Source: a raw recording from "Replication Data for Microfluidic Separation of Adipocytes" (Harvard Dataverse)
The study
Adipocytes (fat cells) are large, fragile and hard to separate by size. The authors adapted deterministic lateral displacement, which sorts with arrays of pillars, to these cells. The archive holds microscopy of sorted cells still inside the device, plus Coulter Counter measurements.

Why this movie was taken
It is one of three recordings (small-, middle- and large-cell outlets) of one device, made to measure cell sizes, not to track cells. It shows suspended cells after sorting, in the outlet's parallel channels. Species, fat depot and viability are not recorded; the cells are inferred to be unfixed. Free lipid droplets, if present, cannot be told from cells. Single grey panel, transmitted light (inferred), no marker reported; 4x objective, 4 µm per pixel, field 2.05 mm wide, 2 ms exposure. 225 consecutive frames, 0.1086 s apart, 0 to 24.3 s: the start of a 54.2 s recording. No stimulus is recorded. Contrast is fixed, with no time binning or shading correction. Flow, inferred to run left to right, is undersampled: a free cell crosses half or more of the field between frames and appears in only one or two. Objects at similar positions in successive frames are different unless stuck, so differences are not growth, division, fusion or backward motion.

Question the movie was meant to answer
What is the size distribution of the cells reaching the middle-cell outlet?

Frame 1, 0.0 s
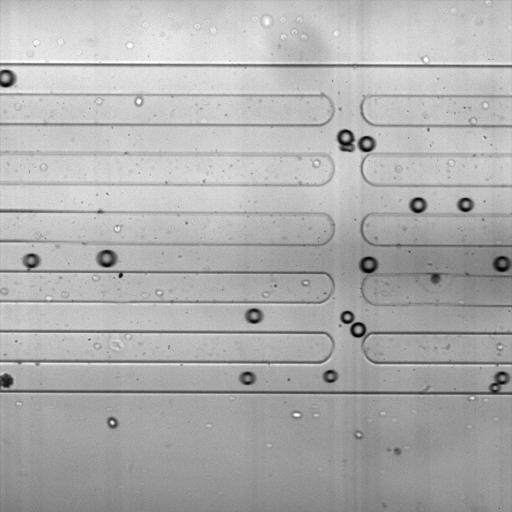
These are suspended, probably living fat cells that have already been sorted by size and are being carried through six parallel outlet channels, each roughly 120 µm wide. A mature white adipocyte is typically almost all one triglyceride droplet, with a thin shell of cytoplasm and the nucleus pressed to its edge, so stored fat largely sets its diameter. That fat bends light more strongly than the watery medium, which explains the dark rim and bright centre of each sphere. The thin shell also makes the cell fragile. Upstream, pillars push cells above a critical size sideways while smaller ones follow the flow, and this recording asks what sizes reach the middle outlet.

About sixteen round bodies are present, mostly some 60 to 80 µm across the dark rim, with a few nearer 40 to 50 µm, so the fraction looks fairly uniform but not pure. Their round outlines suggest they came through sorting intact, though free lipid droplets would look the same. Several bodies touch or nearly touch at the gap between the dividing walls, one beside a flattened fragment, probably debris; they may be lodged there, which later frames can test. A dark, irregular clump in the lowest channel is probably aggregated cells or tissue debris.

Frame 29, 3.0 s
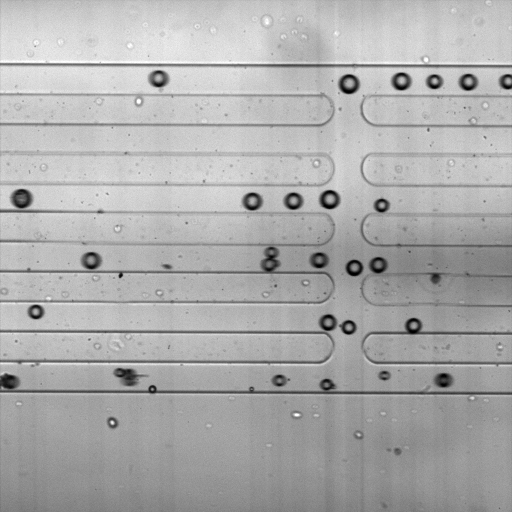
The flow keeps renewing the fat cells, so each view samples new individuals rather than the same cells changing. The bodies at the gap have been replaced by others, so I withdraw the suggestion that they were lodged. The dark clump in the lowest channel stays in place and is evidently stuck; by 3.0 s it looks larger, perhaps because other material is caught on or passing it.

Nearly 30 bodies are now visible, unevenly spread: the second channel is empty while others carry trains of cells. Most are still about 60 to 80 µm across, while the lowest channel also carries bodies of about 20 to 35 µm, which could be small adipocytes or fat released from broken cells. The largest so far, about 115 to 120 µm, almost filled the top channel at 2.6 to 2.7 s, moving at about 12 mm/s with two evenly grey bodies close behind. It was dark and streaked inside, so it could be a cell with many droplets, a debris-coated cell or a compact aggregate. A ragged mass over 150 µm long crossed the top channel at 0.5 s, probably a tissue fragment or cell aggregate. Touching pairs may be adherent cells or chance neighbours. Stretching along the channels is probably motion smear, not cell deformation.

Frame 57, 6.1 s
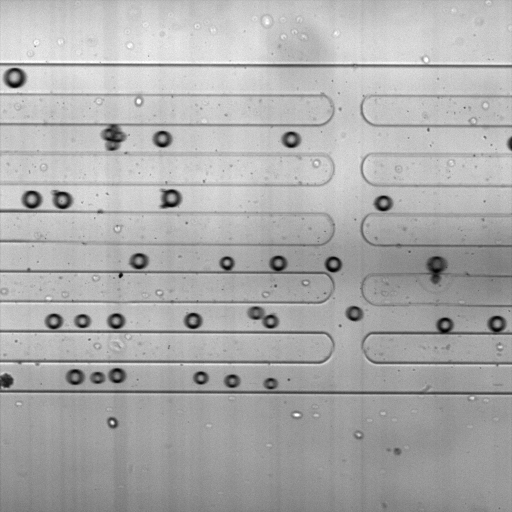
The middle outlet is still delivering an irregular stream of intact-looking fat cells, about 28 at 6.1 s. The second channel, empty at 3.0 s, now carries cells, so that gap was probably a chance fluctuation rather than a blockage. Most bodies remain about 55 to 80 µm across, but the large tail recurs: one at 6.1 s is about 80 to 90 µm, and two of about 100 to 110 µm passed in the top channel at 5.1 s. Both of those were streaked rather than clear inside, like the larger one at 2.7 s, so the biggest bodies may be cells with many droplets or a coating rather than simply cells with one larger droplet.

A lobed cluster of about four small bodies passes in the second channel, and some cells in the third carry ragged fragments. These are probably adipocytes still bound by matrix or stuck to debris; a cluster could sort by its combined size. Paler, blurred partners in some pairs probably lie at another depth, so overlap need not mean adhesion.

The stuck clump is compact again, so its apparent enlargement at 3.0 s was probably passing material rather than accumulation.

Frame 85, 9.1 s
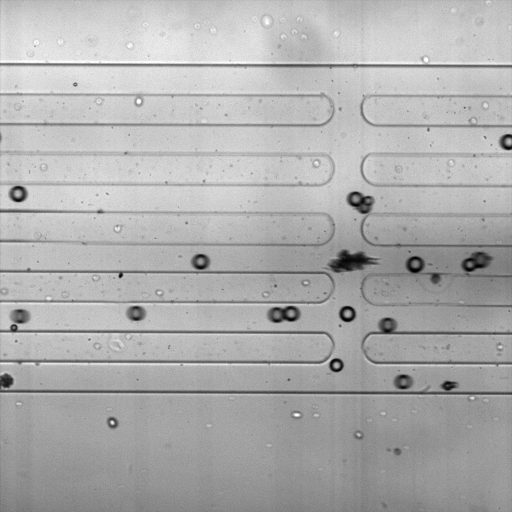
The outlet is still passing mostly intact-looking fat cells, in uneven numbers: trains fill the second and third channels at 8.6 s, when about 34 bodies are present, yet only about 18 remain at 9.1 s. Swings of this size, around a mean near 25, are about what independent arrivals would give, so no rhythm in supply need be inferred. Most rims still measure about 55 to 75 µm. Two bodies of roughly 100 µm, at 7.1 and 8.1 s, nearly span the top channel, so the large tail recurs.

Several bodies have a dark, grainy or streaked interior instead of a clear centre. The large one at 7.1 s does; the one at 8.1 s has a pale centre crossed by streaks, so the two appearances may grade into each other. They could be adipocytes with many small droplets, cells coated in debris, or compact aggregates; without a stain these cannot be separated.

Incomplete tissue dispersal probably explains the ragged mass about 200 µm long at the gap, its length partly motion smear, and the three-body cluster nearby. A single view cannot show whether either is lodged. Bodies of about 20 to 30 µm persist, again possibly small cells or free lipid.

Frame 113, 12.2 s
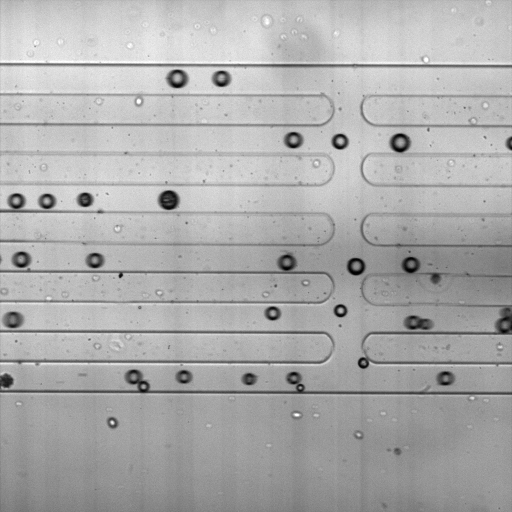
The outlet has moved from a lull back to fuller delivery, with about 30 bodies at 12.2 s against 18 at 9.1 s. The ragged mass and the three-body cluster had cleared the gap by the next view, about 0.1 s later, so they were passing, not lodged; the clump in the lowest channel remains stuck.

Size is graded across the outlet. The typical body is about 75 to 85 µm in the top channel and about 55 to 60 µm in the lowest, though the second and third channels do not follow the order strictly. The top channel repeatedly carries the largest bodies, including a touching pair of over 100 µm at 9.5 s and a dark one of about 115 µm at 11.6 s that nearly fills it, while most bodies of about 30 to 45 µm travel in the two lowest channels. This is probably residual lateral sorting from the pillars, so all six channels must be pooled for a fair size distribution.

A body of about 80 µm in the third channel has a dark interior with a smooth, round edge, favouring a cell with many droplets or a debris coating over a loose aggregate. Its internal streaks lie along the flow, so motion smear probably hides any individual droplets.

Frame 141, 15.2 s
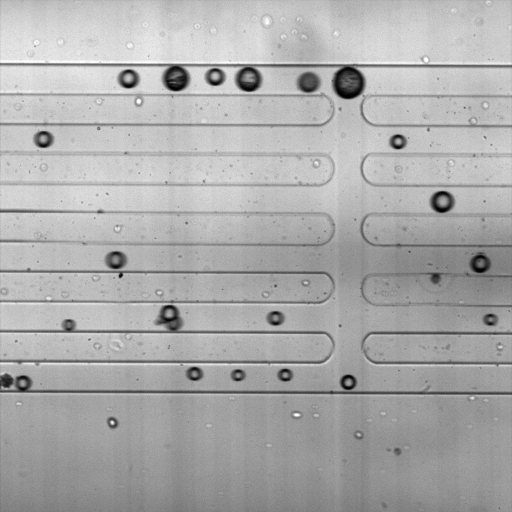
The outlet is still delivering mostly intact-looking fat cells, and its large-size tail again arrives as a group. At 15.2 s six of about 21 bodies share the top channel: two of about 100 µm and, at the gap, one of about 125 µm, as wide as the channel itself; a similarly large one passed at 13.1 s. The lowest channel carries bodies of only about 50 to 60 µm across the flow. This strengthens the case for residual lateral sorting, though not a strict one: a 90 µm body travels in the third channel.

The largest and one of the 100 µm bodies are dark and streaked but smoothly round, so whole cells with many droplets or a debris coating remain likelier than loose aggregates; the other has a paler streaked centre. A dark body in the top channel at 14.5 s trails a fine strand, so attached fibre or debris is the better explanation there. Soft bodies that deform under shear can act smaller than they are in pillar arrays, as shown for white blood cells [PMC4213443], which could explain the largest bodies here. An evenly grey body beside the largest lacks a bright centre; it may be defocused or a damaged cell.

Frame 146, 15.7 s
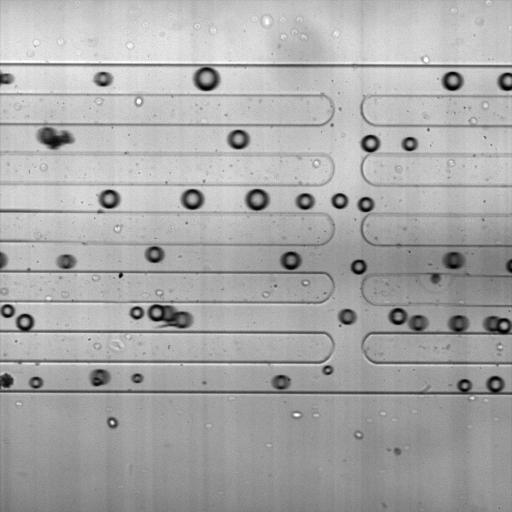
The outlet has moved from sparse delivery into its densest view so far, with about 40 fat cells at 15.7 s against 21 at 15.2 s. The large dark group left the top channel within about 0.2 s, so even the body as wide as the channel did not lodge.

The next large arrival there, about 105 µm across, has a clean dark rim and bright centre, as expected of an adipocyte dominated by one fat droplet. At 15.4 s a much smaller body with a dark interior passed in the third channel. Dark interiors are therefore commonest among the largest bodies but not confined to them, and probably reflect many droplets or a coating.

Bodies of about 85 to 90 µm in the third channel again show that sorting across the channels is loose. A ragged mass about 150 µm long in the second channel and a row of three bodies with a wispy strand in the fifth are probably incompletely dispersed tissue. If bound together, such groups should not be counted as single cells.

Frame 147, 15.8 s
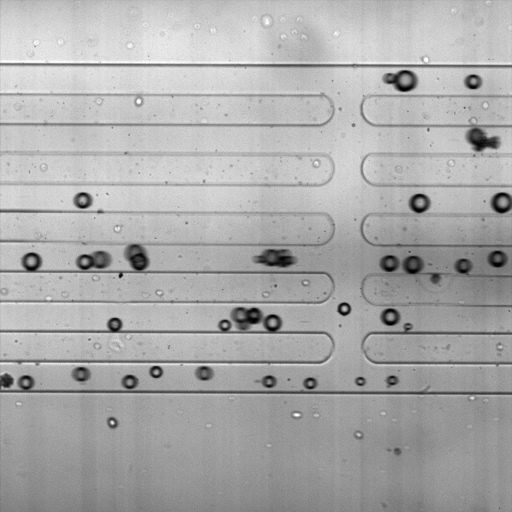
The flow is fast enough to replace most of the cells in one interval, but a few can tentatively be matched by shape and spacing. Two cells of about 80 µm beyond the gap in the third channel are probably the rearmost pair of the previous train, then well upstream of the gap, since their spacing is the same. The match implies roughly 11 mm/s. The ragged mass in the second channel reappears further downstream with the same lobed outline, which favours tissue bound together over chance neighbours. It covered the distance at nearly 16 mm/s, so it probably rode nearer mid-depth, where flow is fastest.

Delivery has eased slightly to about 35 bodies and moved into the lower channels. The second channel carries only the mass, while the lowest holds nine cells, mostly 40 to 70 µm, again fitting the size gradient.

In the fourth channel, a sharp cell overlaps a paler one and its centre looks dark and streaked. They probably lie at different depths, so some dark interiors noted earlier could be superposition rather than many droplets or a coating.

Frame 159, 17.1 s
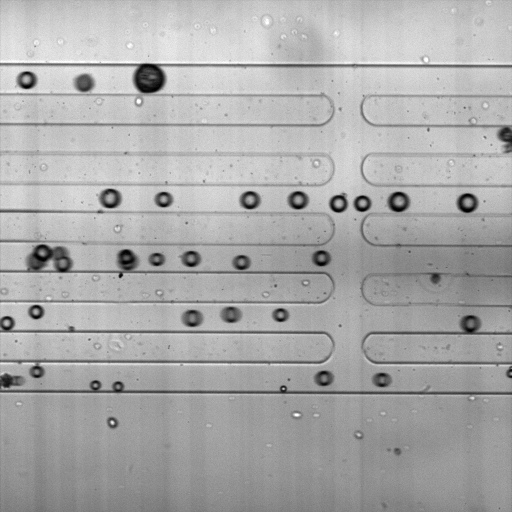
The outlet delivers another lull and burst of mostly intact-looking fat cells, thinning to about 20 at 16.3 s, then recovering to about 40 at 16.9 s and 36 now. The burst moves between channels: the lowest carried about 13 cells at 16.9 s, while eight now travel singly through the third, all roughly 65 to 90 µm with clear centres, as expected when one droplet dominates.

A dark, streaked body of about 125 µm again fills the top channel, while one of about 25 µm travels in the lowest, consistent with the loose size gradient. The large body has a single smooth outline, and a cell of about 80 µm in the third channel at 16.7 s was streaked without an overlapping neighbour. Superposition therefore cannot explain every dark interior; many droplets or a coating remain possible.

The evenly grey body behind the large one is again probably defocused or damaged. The stuck clump now trails a fringe, either caught or passing material.

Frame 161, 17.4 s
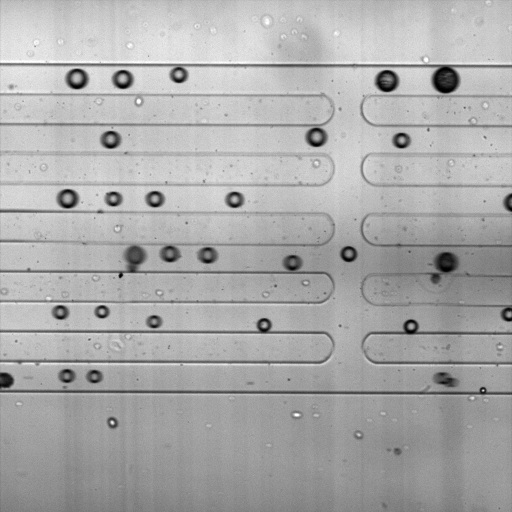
The same fat cells can now be followed from view to view, and they travel at different speeds. In the top channel the 125 µm body, the grey body and the cell behind keep their order, moving at about 11 to 12 mm/s with the largest slightly slowest, as expected for a body nearly filling its channel. In the lowest channel, two small bodies near the outer wall move at about 8 mm/s. The 25 µm one, closest to that wall, makes only about 4 mm/s and stays in view throughout, probably because flow is slowest there. Such slow bodies are seen repeatedly, so pooling every view would overcount the small tail.

Two dark bodies of about 90 and 110 µm also reappear downstream, still streaked. This favours real internal structure or a coating over chance overlap. The grey body stays grey, which fits either defocus or damage. The clump's fringe disappeared, so it was probably passing material. Delivery eases to about 28 bodies.

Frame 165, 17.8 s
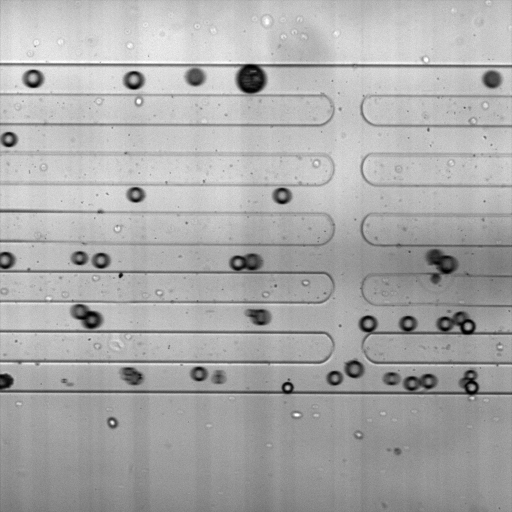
The outlet goes from carrying large fat cells in its upper channels to a dense run of smaller ones in its lowest two, which hold about 20 of the 36 bodies at 17.8 s. Arrivals in the top channel nearly ceased at 17.6 s, then resumed with two separate dark bodies. The one at 17.8 s is round and about 120 µm across; the one before it was about 135 µm long but no wider, so the walls may have squeezed it, as expected of a soft cell.

Each large body was trailed by a grey one. The first grey body reappears downstream at about 10 mm/s, but the grey body at 17.2 s kept up with its neighbours at about 11.5 mm/s, so grey bodies do not consistently lag. Speed therefore does not decide between defocus near the floor or ceiling, damage or a coating.

In the fourth channel, an overlapping pair keeps its arrangement if matched at about 15 mm/s. Other cells there mostly move at about 11 to 12 mm/s, as in the other channels, so the pair probably lies nearer mid-depth; speed through a channel then depends on position, another potential counting bias.

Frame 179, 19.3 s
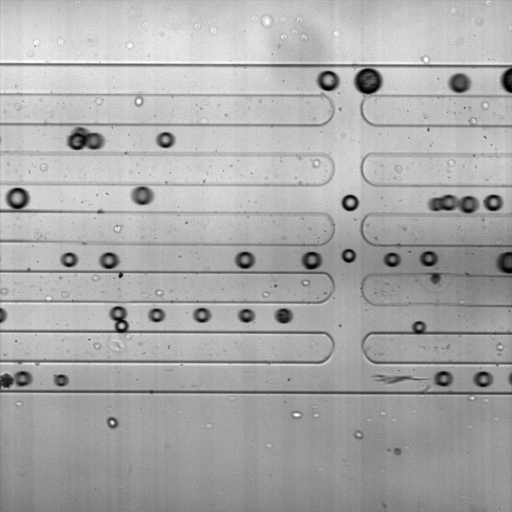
The outlet goes through another lull and recovery, thinning to about 16 fat cells at 18.6 s and 15 at 18.9 s before returning to about 36. The top channel is empty or nearly so from 18.0 to 18.9 s, then receives a close group at 19.0 s, so the largest bodies again arrive clustered. A dark, streaked body of about 120 µm leads it, with grey and clear-centred bodies crowded behind. Short samples could therefore over- or under-represent the large tail.

Within that channel, a body of about 100 µm with a clear centre is followed by streaked ones of about 105 to 110 µm. Both kinds have sharp rims, so focus alone is unlikely to explain the dark interior; many droplets or a coating remain likelier. Grey bodies accompany the group again, and one of them slightly outruns its neighbours between 19.2 and 19.3 s, so they need not be slow-moving cells near the floor or ceiling. A recurring cell state or coating is somewhat more plausible beside defocus.

A frayed strand about 240 µm long now lies in the lowest channel, aligned with the flow. It is probably matrix fibre left from tissue dispersal, or a stray fibre; one view cannot show whether it is caught.

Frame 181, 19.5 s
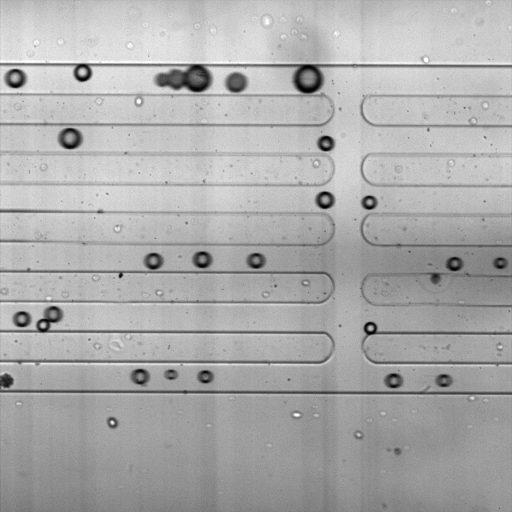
The largest fat cells again arrive as a group rather than evenly. The top channel empties at 19.4 s, then carries seven bodies at 19.5 s, while the total falls to about 25. One of about 120 µm has a broad, pale centre, whereas a streaked body of about 110 µm follows it, so size alone still does not predict the interior.

Three grey bodies accompany this group, two of them touching or overlapping the streaked one. Such repeated association makes a real cell state or coating more plausible, although overlap at another depth remains possible.

Cells in the gap tend to look rounder and sharper than those within channels. Flow probably slows where the walls end and the passage widens, supporting motion smear rather than deformation. A body of about 55 µm now touches a wall tip just beyond the gap; whether it has caught is uncertain. The frayed strand was gone by 19.4 s, so it was passing.

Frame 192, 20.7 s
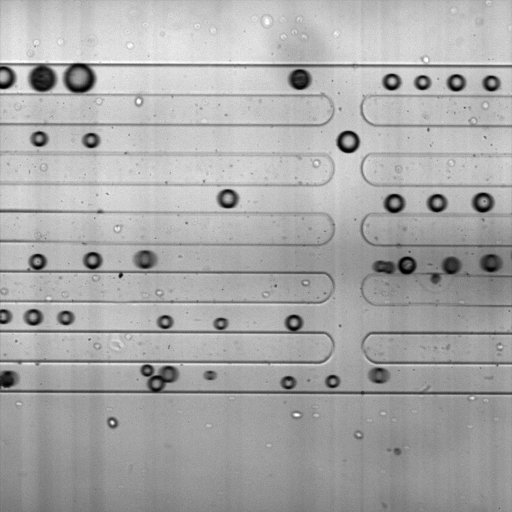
The outlet's channels fill independently of one another, so the size mix keeps changing. At 20.5 s the top channel is empty while the lowest two hold over 20 of roughly 36 fat cells. At 20.7 s the total is similar, but eight cells occupy the top channel, including a dark, streaked one of about 110 µm touching or nearly touching a clear-centred one of about 120 µm. Bodies of about 20 to 35 µm pass in the lowest channel at 20.3 s, so the loose size gradient holds.

Grey bodies now travel in the third channel at 20.3 s and the fourth at 20.7 s without a large companion. Company with large cells is therefore not required for this appearance; defocus, damage or coating remain possible.

The body at the wall tip was gone by 19.7 s, so it had not caught. Others lie between the facing wall ends at 19.7 and 20.2 s, so cells can leave their channel's line in the gap. Few can be changing channels, however, because each channel's average cell size so far is almost the same upstream and downstream of the gap.

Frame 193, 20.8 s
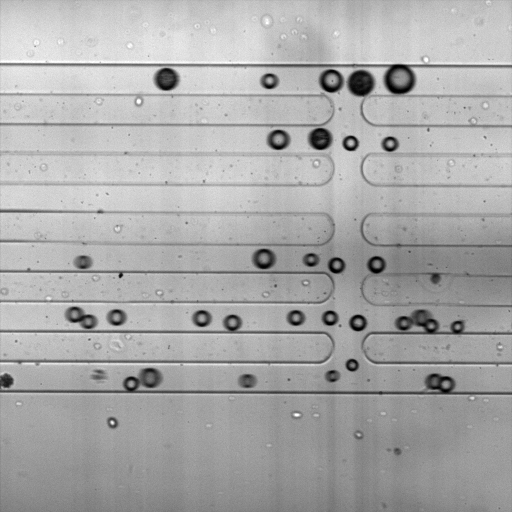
The flow carries a group of large fat cells intact into the gap, where neighbours can bunch without sticking. In the top channel a clear-centred body of about 120 µm, the dark one of about 110 µm and a clear cell behind keep their order, moving at about 12 mm/s. The first two keep a visible space between them, so they are neighbours rather than an adherent pair. The third closes on the dark one, and a pair of smaller cells in the second channel also draws closer, as expected if cells slow where the passage widens.

At the gap the dark cell's interior looks grainier and less streaked, which supports smeared granular texture: many droplets or a coating.

In the lowest channel a trio seems to have dispersed, if matched correctly. One small body now lies near the wall line in the gap and could be changing channels. Delivery stays at about 34 bodies, but the third channel is empty.

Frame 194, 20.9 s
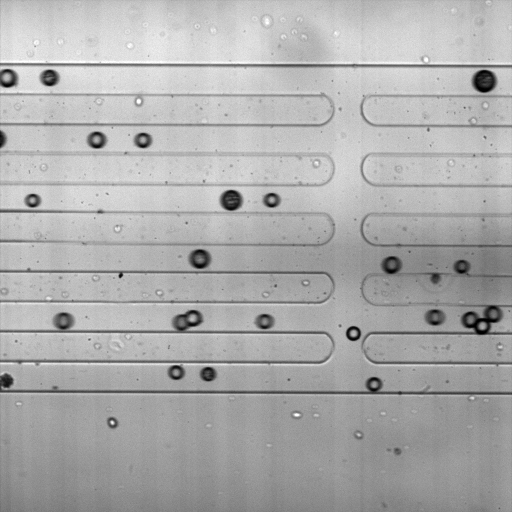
The large-cell group has passed and delivery drops from about 34 to 24 fat cells, spread over all channels including the third. In the top channel the bunched group has gone, so nothing lodged at the gap. The dark, streaked body of about 90 µm behind it probably reappears downstream at about 12 mm/s, still dark.

Similar interiors now occur in a body of about 85 µm in the third channel and one of only about 60 µm in the lowest. Neither overlaps a neighbour, so whatever causes the texture, many droplets or a coating, spans sizes and channels.

In the lowest channel, a faint strand by the outer wall stays in place while the touching pair beside it moves on. It is probably caught fibre or debris, not something binding those cells. At the gap, the earlier small body has gone and another, about 60 µm, now lies on the wall line beside the fifth channel. Cells thus often drift onto that line, but none has been followed into another channel.

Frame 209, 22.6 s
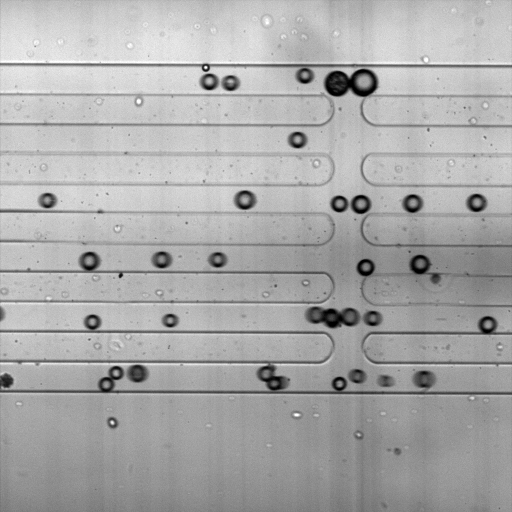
The outlet recovers from 24 to about 36 fat cells, and the large ones arrive in separate groups. Dark bodies of over 100 µm pass in the top channel at 21.1 to 21.4 s, the channel is empty at 21.5 and 21.7 s, and at 21.9 s it holds eight bodies, including two dark ones of about 110 to 120 µm with grey ones beside them.

At 22.5 s a clear-centred body of about 110 µm and a dark one of about 100 µm arrive in contact, and they reach the gap at 22.6 s at about 10 mm/s with their spacing unchanged. They may be adherent, or simply neighbours travelling together. The dark interior is grainy rather than streaked at the gap, as at 20.8 s, supporting real texture smeared by motion elsewhere.

A sharp body of only about 30 µm hugs the outer wall of the top channel. Matched with 22.4 s, it creeps along at under 3 mm/s, as expected where flow is slowest. It could be a small adipocyte or free lipid, and it shows that small bodies, and the overcounting they cause, are not confined to the lowest channel.

Four cells bunch and overlap at the fifth channel's gap, probably because they slow there; adhesion is untested. Another body lay on the wall line beside that channel at 22.0 s but did not lodge.

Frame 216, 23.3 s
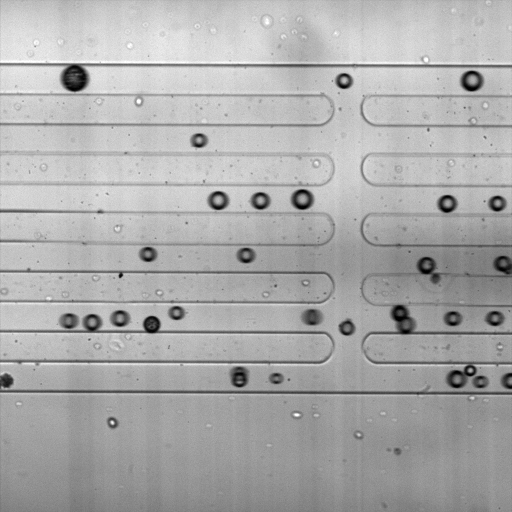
Fat cells at the channel walls lag well behind the main stream. The body of about 30 µm on the top channel's outer wall slows from just under 3 to a steady 2.1 to 2.2 mm/s past the gap and leaves by 23.2 s. It stayed in view for eight frames, against about two for a mid-channel cell, so pooling views would overcount it four- to fivefold. A large dark body overlapped it at 22.7 s without dislodging or capturing it, so contact need not mean adhesion.

In the lowest channel, a body of about 50 µm by the inner wall, if matched correctly, moves at 5 to 6 mm/s. It lay on the wall line in the gap at 23.2 s yet continued in the same channel, so that position alone is weak evidence of channel switching.

A dark cell of about 70 µm touching a fifth-channel wall is sharp and grainy, as expected if it moves slowly there; this supports smeared granular texture elsewhere. Delivery recovers from about 22 to 32 bodies.

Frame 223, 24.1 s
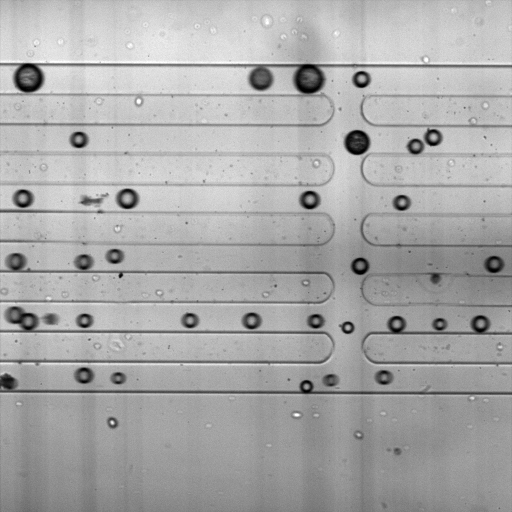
The outlet again delivers its largest fat cells in a cluster, and the large tail is not confined to the top channel. Two bodies of about 115 to 120 µm and a softer grey one of about 95 µm occupy the top channel at 24.1 s, while dark bodies of about 100 µm pass in the second at 23.5 and 24.0 s. Each of those two keeps its dark interior when matched downstream at about 12 mm/s, so this is probably a lasting property of the body, as with many droplets or a coating.

Cells slow near the gap. The grainy fifth-channel cell, if matched correctly, goes from about 6 to 2 mm/s across it. A body of about 50 µm sits between the facing wall ends at both 24.0 and 24.1 s; it may have nearly halted, or be a successor.

Delivery rises from about 24 to 36 bodies. Ragged material in several channels passes without lodging where it can be checked, and is probably incompletely dispersed tissue.

